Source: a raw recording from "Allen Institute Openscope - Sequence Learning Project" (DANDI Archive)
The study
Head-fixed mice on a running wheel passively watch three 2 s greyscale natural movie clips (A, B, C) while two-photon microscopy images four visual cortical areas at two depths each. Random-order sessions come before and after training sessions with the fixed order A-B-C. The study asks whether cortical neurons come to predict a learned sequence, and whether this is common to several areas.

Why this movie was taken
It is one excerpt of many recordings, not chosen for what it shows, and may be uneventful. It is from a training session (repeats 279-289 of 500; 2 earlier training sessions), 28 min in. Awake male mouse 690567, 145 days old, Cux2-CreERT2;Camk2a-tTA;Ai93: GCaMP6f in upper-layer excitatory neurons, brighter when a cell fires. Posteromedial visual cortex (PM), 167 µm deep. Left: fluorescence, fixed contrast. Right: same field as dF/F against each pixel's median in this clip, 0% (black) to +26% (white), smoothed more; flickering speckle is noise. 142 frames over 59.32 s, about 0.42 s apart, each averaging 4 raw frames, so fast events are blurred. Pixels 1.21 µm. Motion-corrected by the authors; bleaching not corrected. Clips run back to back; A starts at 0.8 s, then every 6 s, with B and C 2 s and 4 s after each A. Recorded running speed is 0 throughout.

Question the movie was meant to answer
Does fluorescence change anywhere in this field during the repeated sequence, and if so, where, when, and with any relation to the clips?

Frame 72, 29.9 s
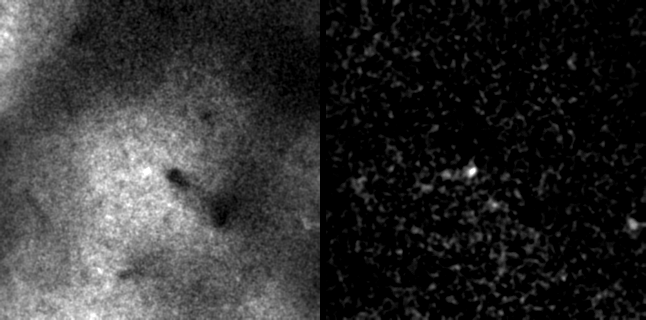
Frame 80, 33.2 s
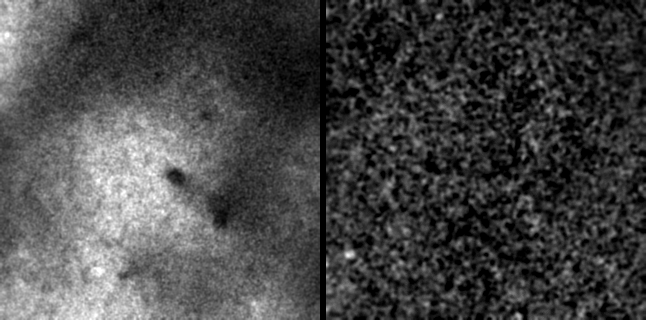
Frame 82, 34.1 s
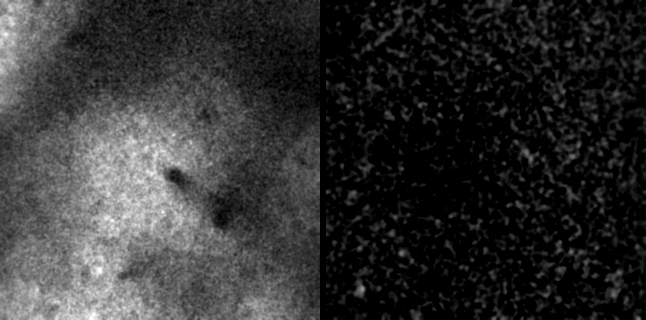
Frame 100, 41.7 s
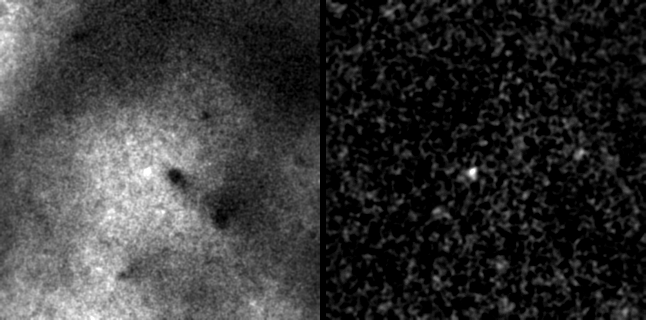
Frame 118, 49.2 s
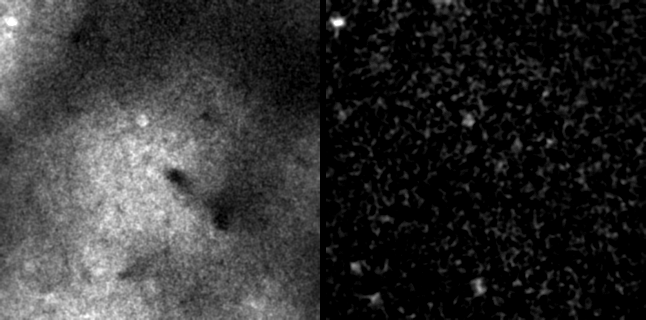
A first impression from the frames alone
One late-A pass recruits an unusually large group, and the usual B response is then missing. At 38.3-38.7 s many distant somata light together and clear by 39.5 s, while other passes at this phase show one to three. Some are regular members: the shadow-band cell is at its usual phase, and one of the touching pair is at the place that fires late in A again at 50.5 s. The neuron usually seen just into B is already bright here, before B starts. The lower B cell then fails in the following B clip. Inference: a momentary rise in gain or a gaze change may have pushed normally subthreshold late-A or anticipatory input above threshold, with inhibition following. Running speed is zero, so locomotion does not explain it. One event cannot link the missing B response to the burst, because the B cell also misses other passes.

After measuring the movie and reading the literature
One movie pass briefly recruits unusually many neurons
In one of ten showings of the same two-second film clip, about ten to eighteen scattered spots in a mouse visual area, most of them cell-like, lit up together for about a second, and most of the extra ones were silent in every other showing; the cause is unknown and the missing response afterwards was not unusual.

What cannot be tested comes first: with no eye, pupil, face or other-plane data and one event in ten passes, the cause stays open.

The mouse sat still while the sequence A-B-C repeated. In nine passes 2 to 10 ROIs in this PM field were active around the last second of A; in the seventh it was 24. At 38.3 and 38.7 s, 13 and 11 spots exceeded 5 z against a next-highest 7. Most look like compact somata. Image position, focus and background were ordinary, so I take it as neuronal activity. Averaging four raw frames hides the order of firing but cannot make separate cells light up.

Could clip-locked cells have coincided by chance? Shifting each ROI by whole cycles matched the peak in 0.05% of surrogates, and this held at five thresholds and with ROIs spaced 24 um apart. Yet ROIs active in other passes show no excess by themselves (p 0.26-0.60). The event is therefore largely a matter of recruits: 8 of 11 were active in no other pass. Because ROIs were found on this movie, those cells are also selected by the event.

The regulars' timing was tested in two other movies of the same field. Five of seven prefer late A on the previous day, but only two of seven clearly do so in the random-order session before training (group p=0.053). For those two, late-A firing cannot be learned anticipation of B. The recruits lean the same way only weakly; few pass individually and displaced control discs reach similar values.

The proposed sequels fail. The cell said to fire before B fits its usual onset just after B starts. The lower B cell misses four of ten passes here, and 9 of 11 and 4 of 8 in the other two movies. Late-A recruitment and B response correlate negatively but not significantly (rho -0.42, p=0.22; -0.20 without the event), so inhibition is neither shown nor excluded. A field-wide gain rise is unlikely, as early-A cells in the same pass were unremarkable.

The best account is a strong single-trial response through variability shared by part of the population, as described for repeated movies in V1 (PMC8397750) and for quietly awake mice (PMC4534383). A gaze shift or a chance spontaneous event remains possible. The group did not recur in two other movies of this field. This is a well-measured example of an ordinary kind of variability, with little left as new.

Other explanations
1. Gaze change putting different movie content on receptive fields (about 22%). For: silent cells recruited, strongest early-A cell absent, brief. Against: several usual late-A cells kept their phase. Needs the eye trace; cannot be run here.
2. Brief arousal or twitch without running (about 10%). Speed 0 does not exclude it. Against: no neuropil rise or image shift, early-A cells not enhanced. Needs pupil or face video; cannot be run here.
3. Spontaneous population event coinciding with late A by chance (about 9%). For: 8 of 11 recruits were active in no other pass, and their hidden late-A tuning is weak. Against: 6 of 7 regulars were active in frame 92. One event cannot exclude it.
4. Imaging artefact (about 1%). Against: staggered onsets over frames 91-93, individual decays, no focus change or shift.
5. Learned anticipation followed by inhibition of B (about 3%). Against: ROIs 1 and 3 fire late in A before training; ROI 10 fits a post-B onset; B misses are common. For, but not significant: late-A count and B response correlate negatively (rho about -0.4, p about 0.23).

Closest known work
Nearest: PMC8397750 (opened): mouse V1 L2/3, repeated natural movies, sparse episodes at fixed movie times with variable strength, and outlier moments of high population amplitude. Same: fixed-phase sparse firing with variable strength. Differs: V1, no trained sequence, no single recruitment event examined. Left as new: only one example in PM, with normally silent cells joining.
PMC4534383 (opened): shared multiplicative and additive variability in V1 of anaesthetised cats and quietly awake mice. Same: shared single-trial fluctuation in still animals. Differs: electrodes, gratings, V1.
PMC8376248 (opened): stable and transient L2/3 ensembles over weeks. Differs: defined by repeated coactivation; ours occurs once.
PMC10506534 (opened): saccade-responsive neurons across mouse visual areas, bears on the gaze rival only.
PMC10849505 (search result only): sequence learning in mouse V1 with increased activity at omitted stimuli; bears on the anticipatory reading.

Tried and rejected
Motion, defocus, global brightness and repeated frames. Field-wide gain rise. Early firing of the B neuron. B failure as a consequence. Recurrence of the group. Limits: ROIs were found on the same movie, so one-off recruits are selected by the event; no cell masks from the authors were used; three recruits at lower right (ROIs 71, 83, 89) are dim and could be processes. A ROI 10 check in the random session crashed; its late-A score there was later -0.22. Averaging and excerpting: four-frame averaging (0.42 s) cannot create spots in separate cells, but it hides true order and can place slightly asynchronous firing in one frame; the per-pixel median and the z scaling are from this minute only; the excerpt gives ten passes of 500, so how rare such events are cannot be told.

